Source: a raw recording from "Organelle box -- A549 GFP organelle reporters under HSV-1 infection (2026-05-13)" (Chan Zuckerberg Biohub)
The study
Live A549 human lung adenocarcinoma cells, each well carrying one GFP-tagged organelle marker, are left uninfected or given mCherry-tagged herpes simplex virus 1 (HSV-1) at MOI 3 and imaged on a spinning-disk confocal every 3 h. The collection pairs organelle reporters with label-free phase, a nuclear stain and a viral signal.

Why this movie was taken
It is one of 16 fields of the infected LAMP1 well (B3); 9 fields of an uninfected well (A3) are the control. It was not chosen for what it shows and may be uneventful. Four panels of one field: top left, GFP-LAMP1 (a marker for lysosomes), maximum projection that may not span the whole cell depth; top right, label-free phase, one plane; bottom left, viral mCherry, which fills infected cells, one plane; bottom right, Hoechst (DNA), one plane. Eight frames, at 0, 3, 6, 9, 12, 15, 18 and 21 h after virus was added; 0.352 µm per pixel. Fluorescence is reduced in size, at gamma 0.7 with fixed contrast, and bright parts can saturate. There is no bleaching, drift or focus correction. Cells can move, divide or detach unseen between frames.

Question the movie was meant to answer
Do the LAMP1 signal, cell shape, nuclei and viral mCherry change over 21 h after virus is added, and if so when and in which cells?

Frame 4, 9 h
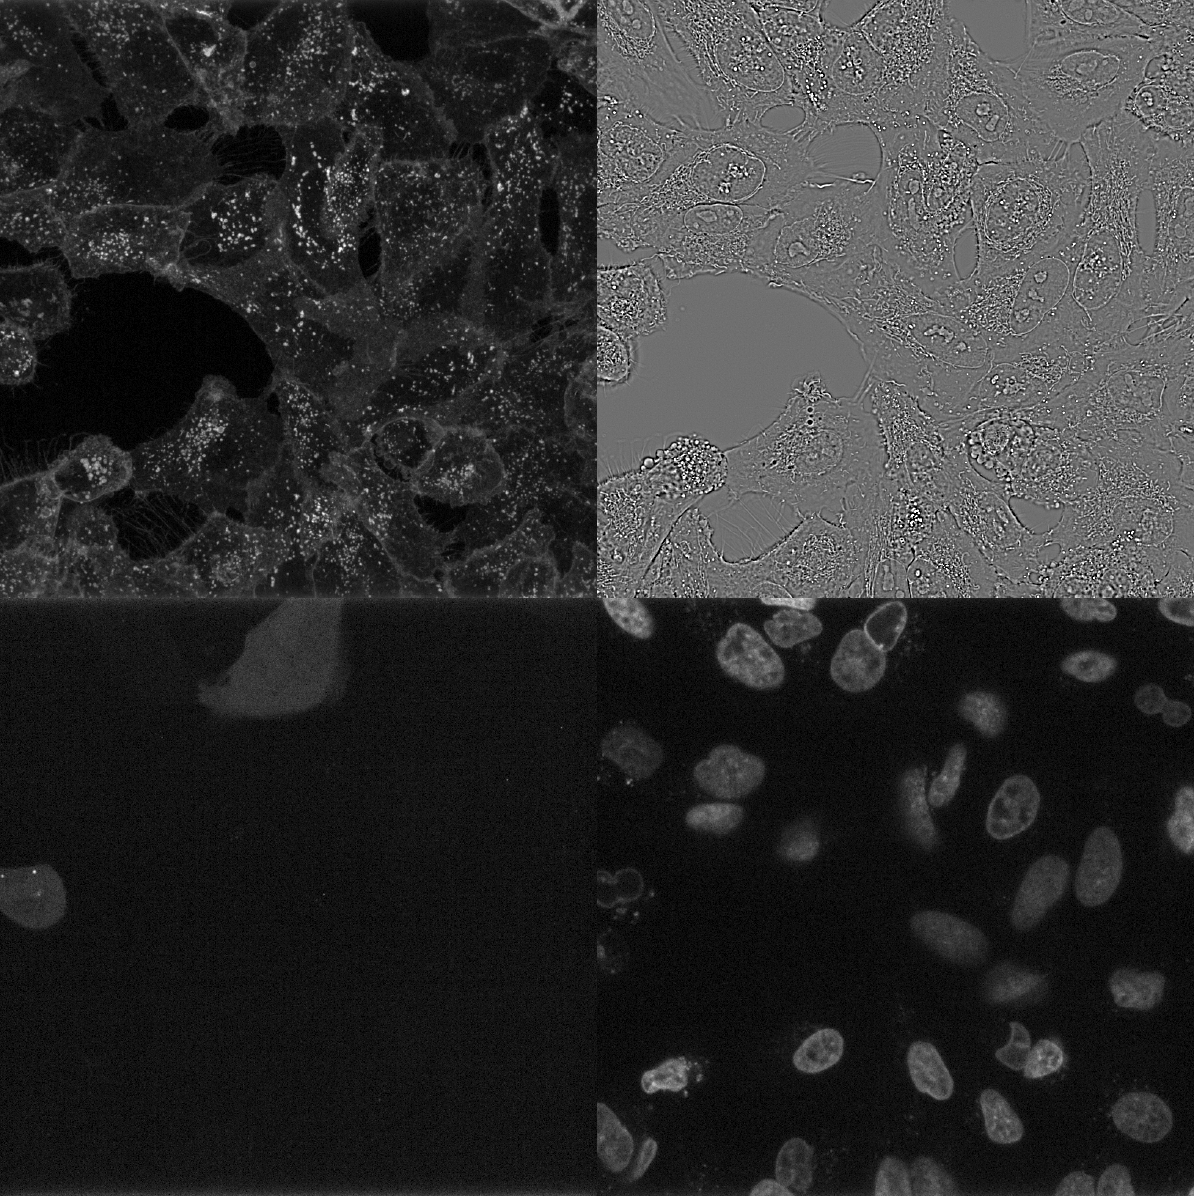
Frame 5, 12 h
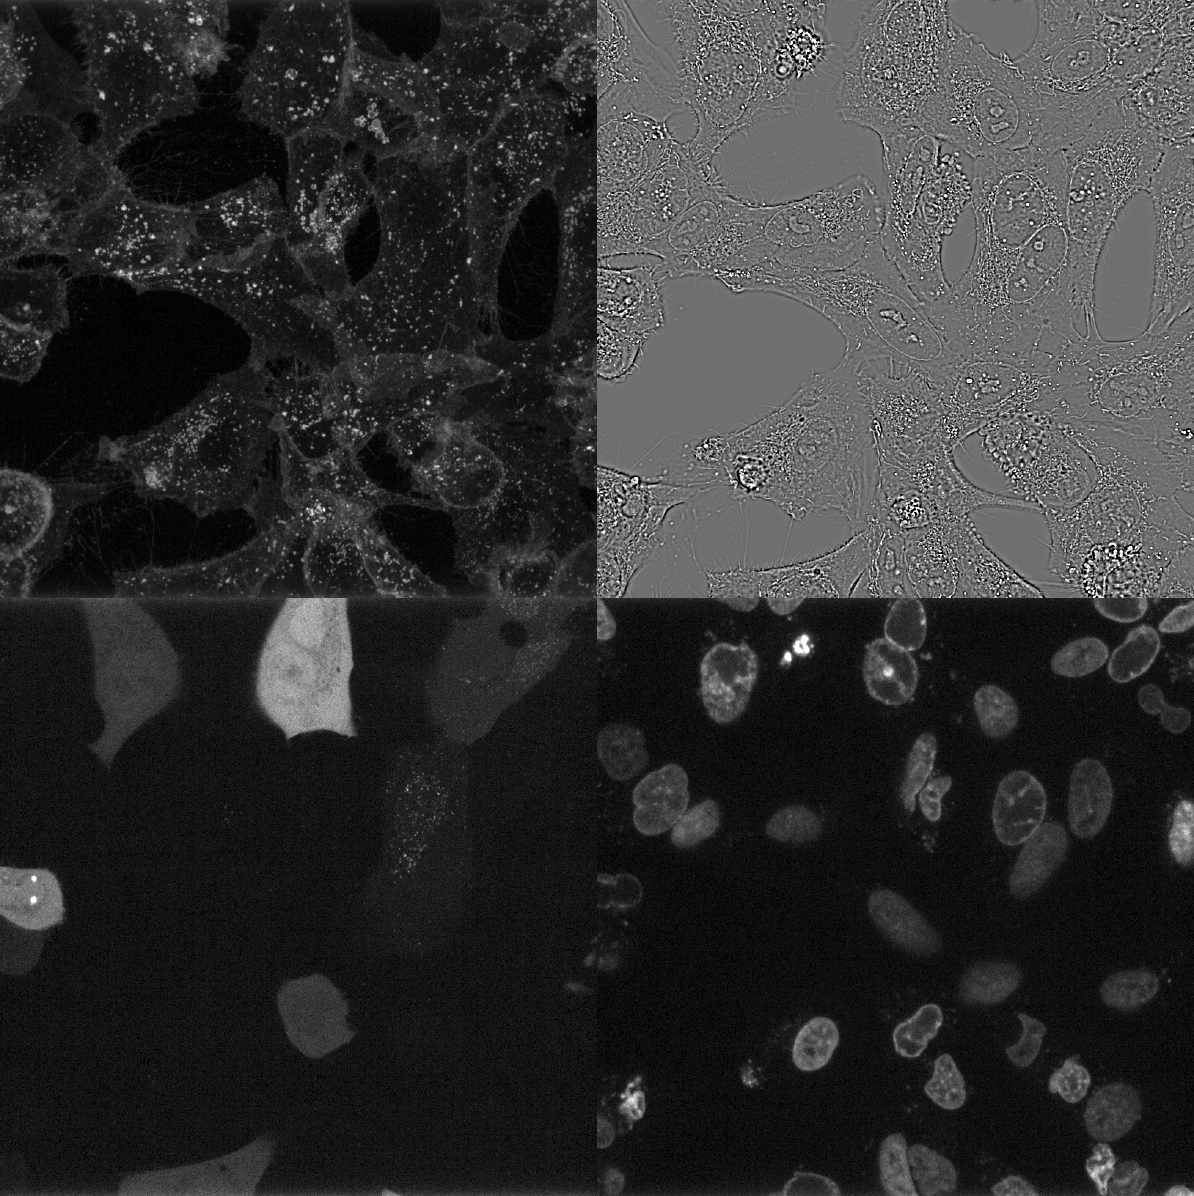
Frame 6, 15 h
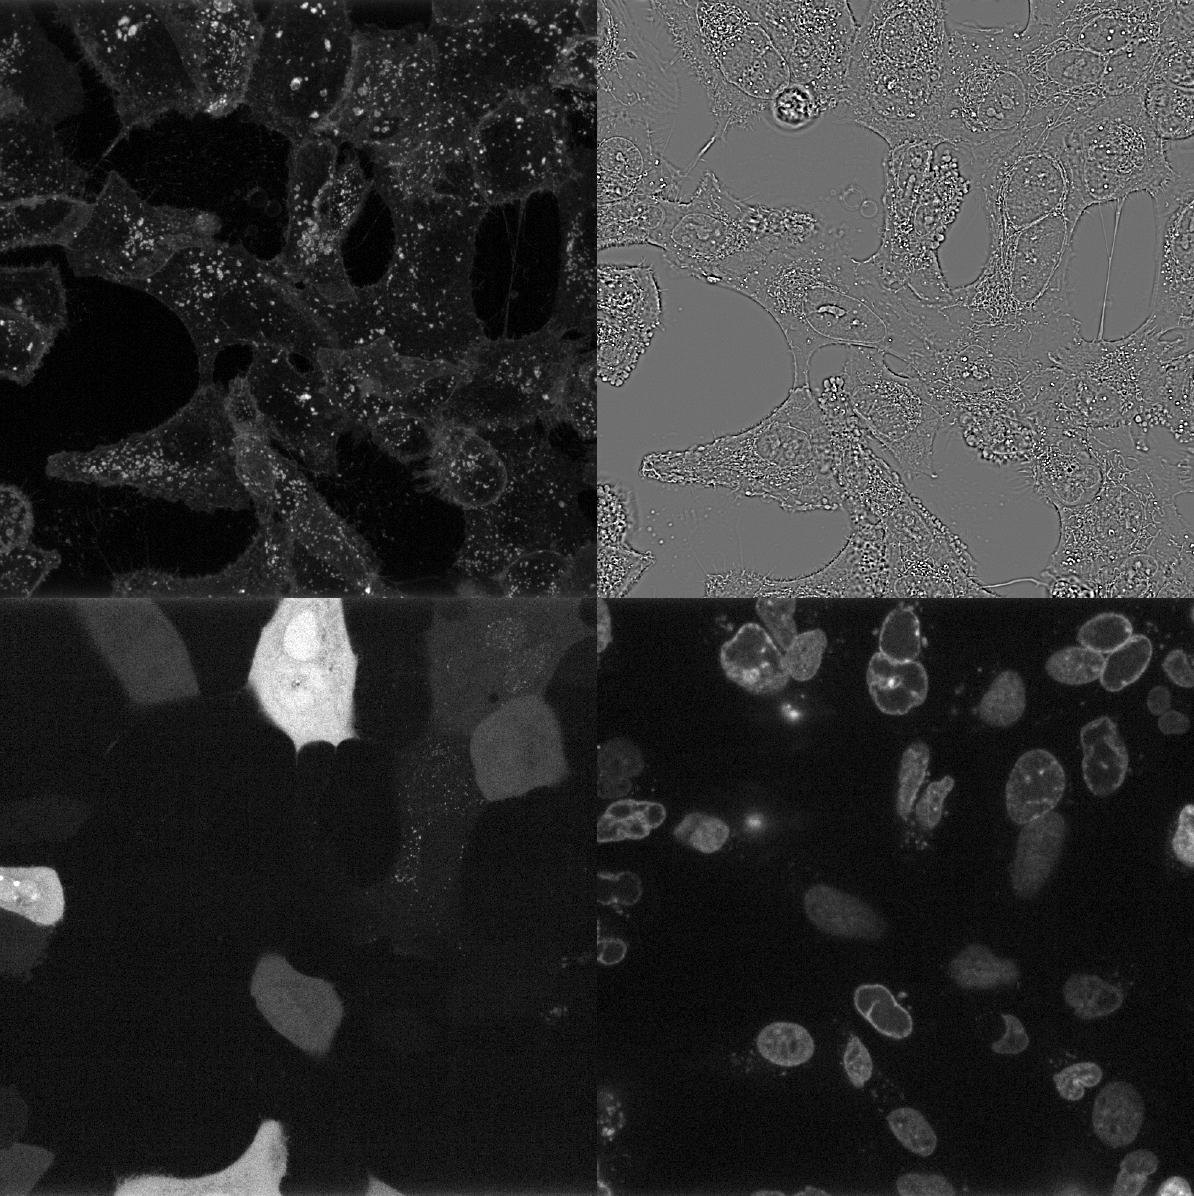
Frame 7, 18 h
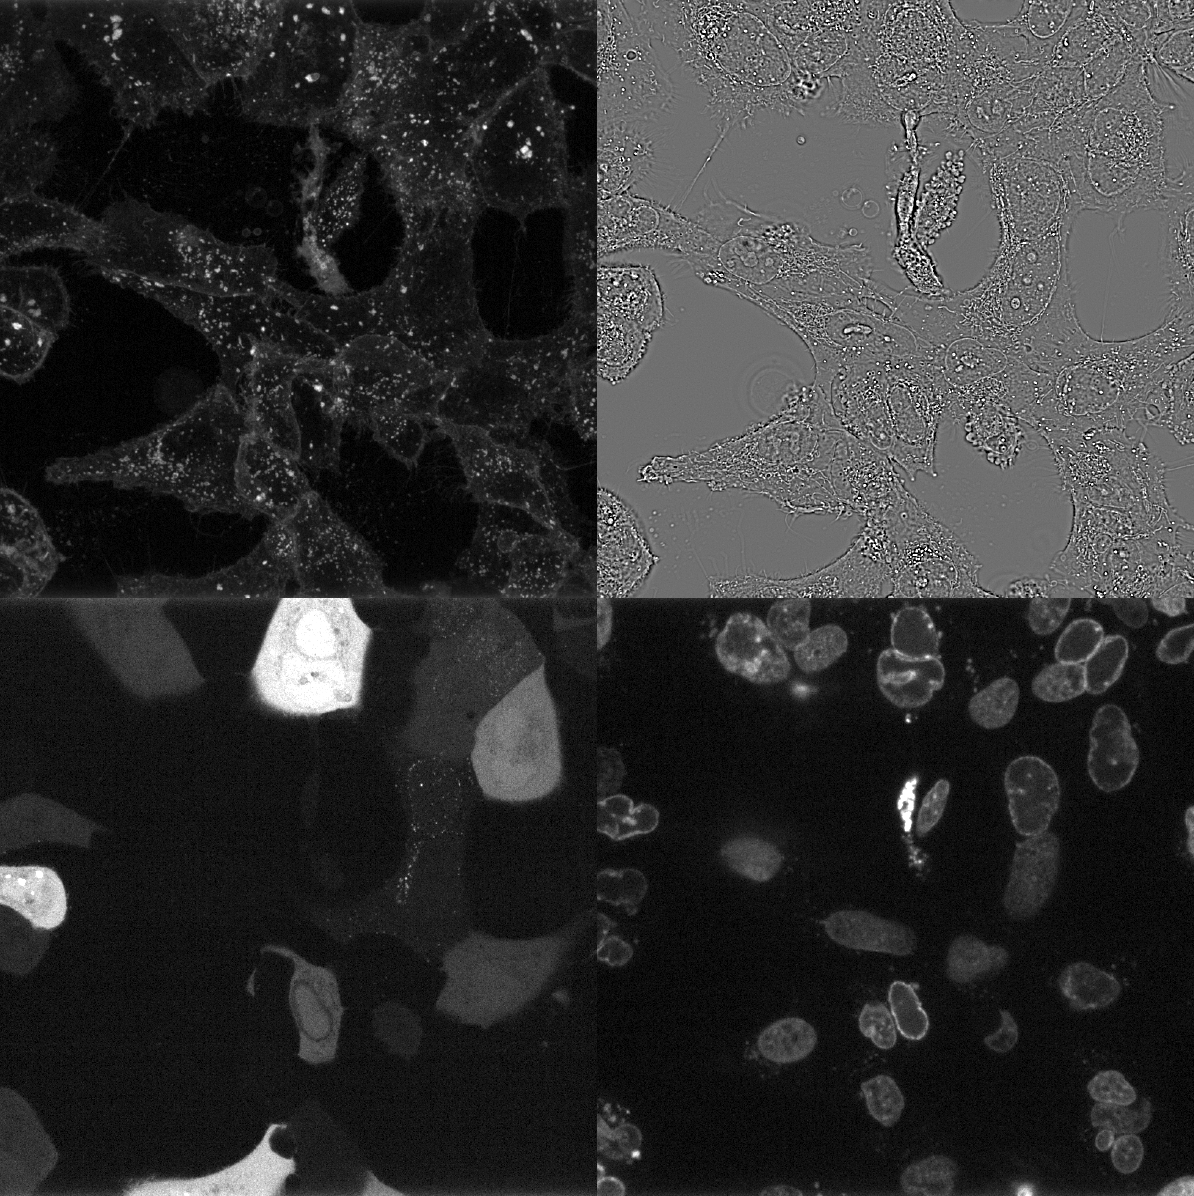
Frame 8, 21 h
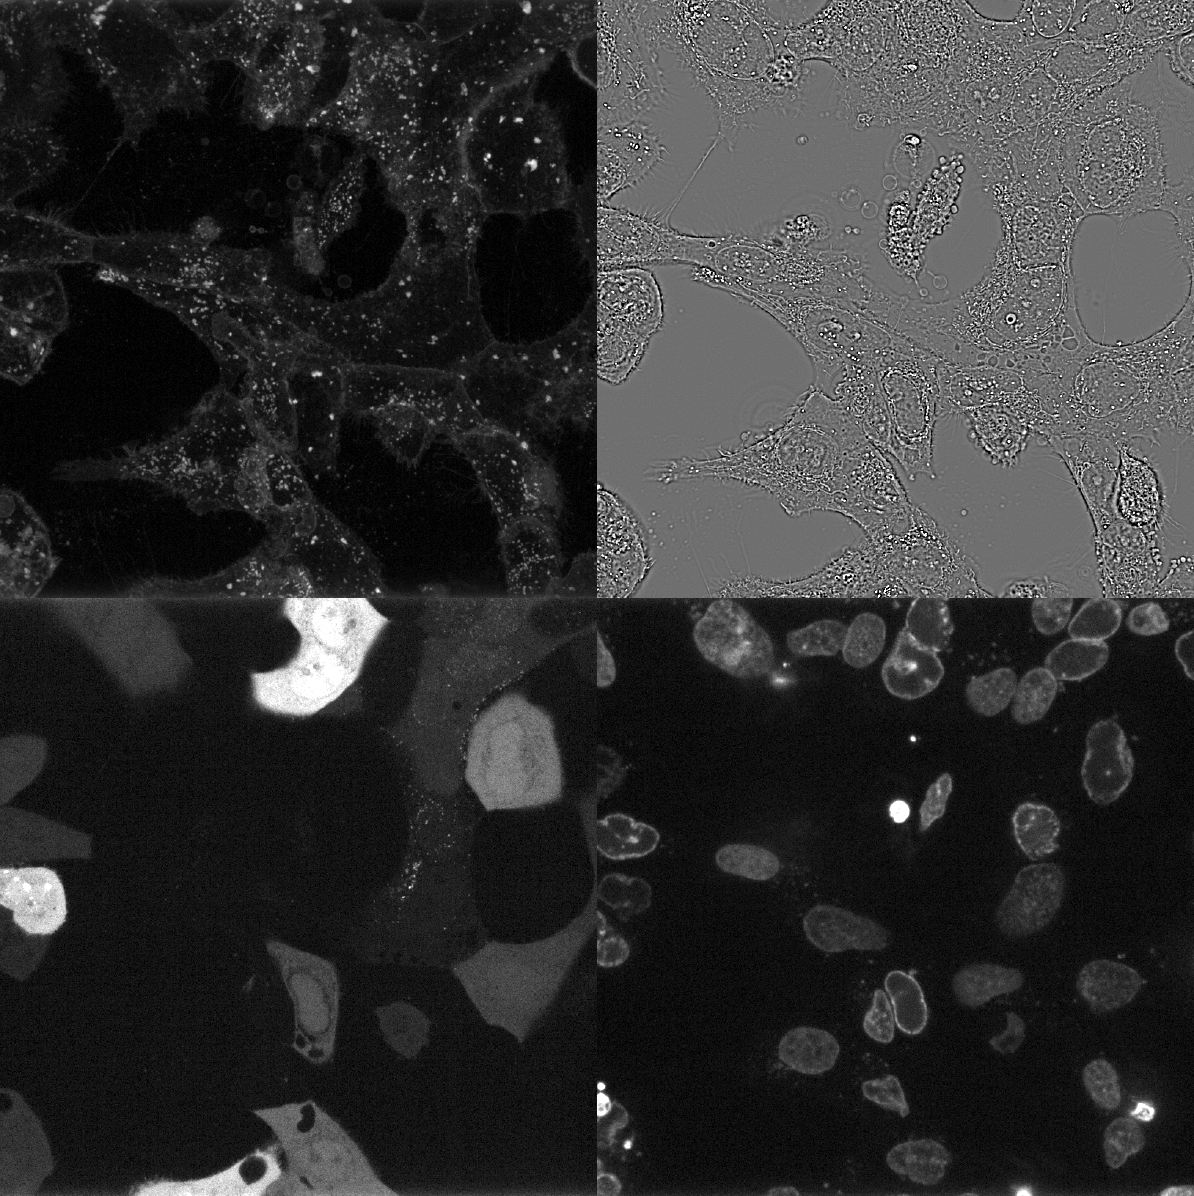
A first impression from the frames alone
One cell holds mCherry puncta for 9 h with little diffuse signal, and the puncta go from scattered to gathered along a curved line. Seen: at 12 h many small mCherry puncta lie scattered over the cell and its nucleus. At 15 and 18 h they gather into an elongated arc or loop toward one side, and at 21 h into a short cluster, while diffuse mCherry stays barely above background. Every other positive cell fills diffusely, so this is a different reporter state. Puncta appear at 12 h, when the adjoining cells are still faint or negative, which weakly argues against simple uptake from bright neighbours. Guesses: capsid or envelope assemblies collecting at the nuclear rim, Golgi or microtubule centre; reporter or virions held in endolysosomes; or a stalled infection.

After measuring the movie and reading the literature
Viral red dots favour one nucleus of two
In one infected cell with two nuclei, small red viral dots appear between 9 and 12 h over the nucleus whose DNA has moved to its edge, and beside the nuclei, but hardly over the other nucleus; this fits known virus-shell assembly, although the nature of the dots was not tested.

What the dots are is untested: the record names no tagged protein, and there is no capsid stain, z-stack or fast imaging. What follows is where and when they appear.

The dots are real. None is detected in this cell at 6 or 9 h; 97 stand above noise at 12 h and 63-99 from then on. Two uninfected movies have no comparable group. The mCherry panel is one plane, so a projection did not make them.

The cell has two nuclei in one weakly mCherry-filled cytoplasm. One nucleus has its DNA drawn into a bright rim, usual in advanced herpesvirus replication; the other is smooth. At four of four times the dots favour the rimmed nucleus: 48, 37, 33 and 20, against 0, 2, 1 and 0. At 12 h the rimmed nucleus has 15 dots per 1,000 pixels, the cytoplasm 4 and the smooth nucleus none, although planted dots were found there in every trial. A second multinucleate cell shows the same contrast, clearest at 12-18 h. So the count is two of two such cells, in one movie. Against it, the second cell's smooth nucleus has two or three dots by 21 h, and the focal nucleus exceeds its near surroundings by only 1.3-1.4-fold at 15 and 18 h.

A rim is not enough. At 15 h only 3 of 10 rimmed nuclear objects in four infected movies had five or more dots, and most of the others could have shown them. Two of three other infected fields had no punctate cells; field_B_3_1 had two.

The reported gathering is partly contrast. The patch beside the second nucleus exists at 12 h; its count falls (26 to 18) while its dots brighten (73 to 119) and total signal is flat. Focus change could contribute.

Lysosomes are unlikely, as LAMP1 is not raised at the dots. Aggregates of tagged protein, known for poor VP26 fusions (PMC3432071), remain possible.

The best inference is viral assemblies, probably capsids, in the replicating nucleus and at the juxtanuclear assembly site. The nearest opened paper, PMC8673650, shows VP26-mCherry capsids in nuclei with marginalised chromatin; PMC12716837 shows juxtanuclear capsids. Cell fusion between 9 and 12 h is inferred from a lost LAMP1 border. What remains new is small: two nuclei in one cytoplasm that differ in dots. Why most positive cells lack dots is open.

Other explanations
Aggregates of reporter or fusion protein (known for badly tagged VP26), or mCherry in other nuclear bodies: 20%. Fits nuclear dots and their rarity; fits the juxtanuclear patch less well. Not excluded.
Reporter or virions held in lysosomes: 10%. LAMP1 at puncta was no higher than at shifted positions, and many dots lie over a nucleus. LAMP1 is a maximum projection and mCherry one plane, so this is not a strict exclusion.
Uptake from outside, or particles or cytoplasm above or below the nucleus: 12%. Density over the rimmed nucleus exceeds cytoplasm and the smooth nucleus, which this does not predict; the weak excess over the near ring at 15-18 h keeps it open.
Autofluorescence or noise: 3%. Two uninfected movies had no group of five or more and 0 nuclei of 203 nucleus-frames with five or more. Faint granular patches in negative cells are dim (a check picture).
Stalled infection is a separate question: diffuse and summed punctum signal are nearly flat for 9 h, but rimmed chromatin suggests that replication advanced. Cannot tell.

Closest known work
Nearest: PMC8673650 (opened, passages): HSV-1 VP26-mCherry, Hoechst, spinning disk, Vero cells; capsid dots concentrate in chromatin-empty regions of nuclei with marginalised chromatin at 4, 8 and 12 h. Same: tag colour, margination, nuclear dots. Differs: known capsid tag, fixed times, fast tracking. Left as new: the contrast between two nuclei in one cytoplasm, counted in two cells of one movie, with dots unidentified.
PMC12716837 (opened, passages): eYFP-VP26 capsids at the juxtanuclear assembly compartment, U2OS at 16 h; clusters in envelopment mutants. Same: juxtanuclear patch. Differs: frozen cells, known tags.
PMC3432071 (opened, passages): wrongly tagged VP26 aggregates in the nucleus; supports the aggregate rival.
PMC4664988 (opened, passages): review; VP26 is the usual capsid tag, and inserted reporters can recombine or be lost.
PMC4431828 (not opened, abstract): VZV, fusogenic; diffuse filling plus capsid puncta in axons.
PMC6570482 (not opened, abstract): large cell-to-cell variation in HSV-1 infection.

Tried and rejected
A per-nucleus count over whole frames gave false hits along top and bottom edges, in uninfected movies too; repeated with edges excluded. In a check, low-amplitude groups over bright cells (background 60 or more) are grain, and joined groups (184 peaks at 15 h) are not single cells. LAMP1 offsets up to 4 px raised the values in inconsistent directions, so no shared misregistration rescues overlap. Phase granules did not match. A blebbing cell in field_B_3_1 has puncta at 15 h and is bright and diffuse at 18 h: one case, and puncta cannot be judged once it is bright. Strict thresholds set by each nucleus's own scatter lose sensitivity where puncta are dense (the second cell's rimmed nucleus at 12 h: 2 at the strict threshold, recovery 0.5; 8 at the lower one).
Processing: the mCherry panel is one plane, so projection did not create the dots. Gamma, fixed contrast and downsizing act alike on uninfected fields, which lack them. Downsizing can merge close dots, so counts are minima. Single-plane sampling and focus changes could alter counts between frames and so the apparent gathering.

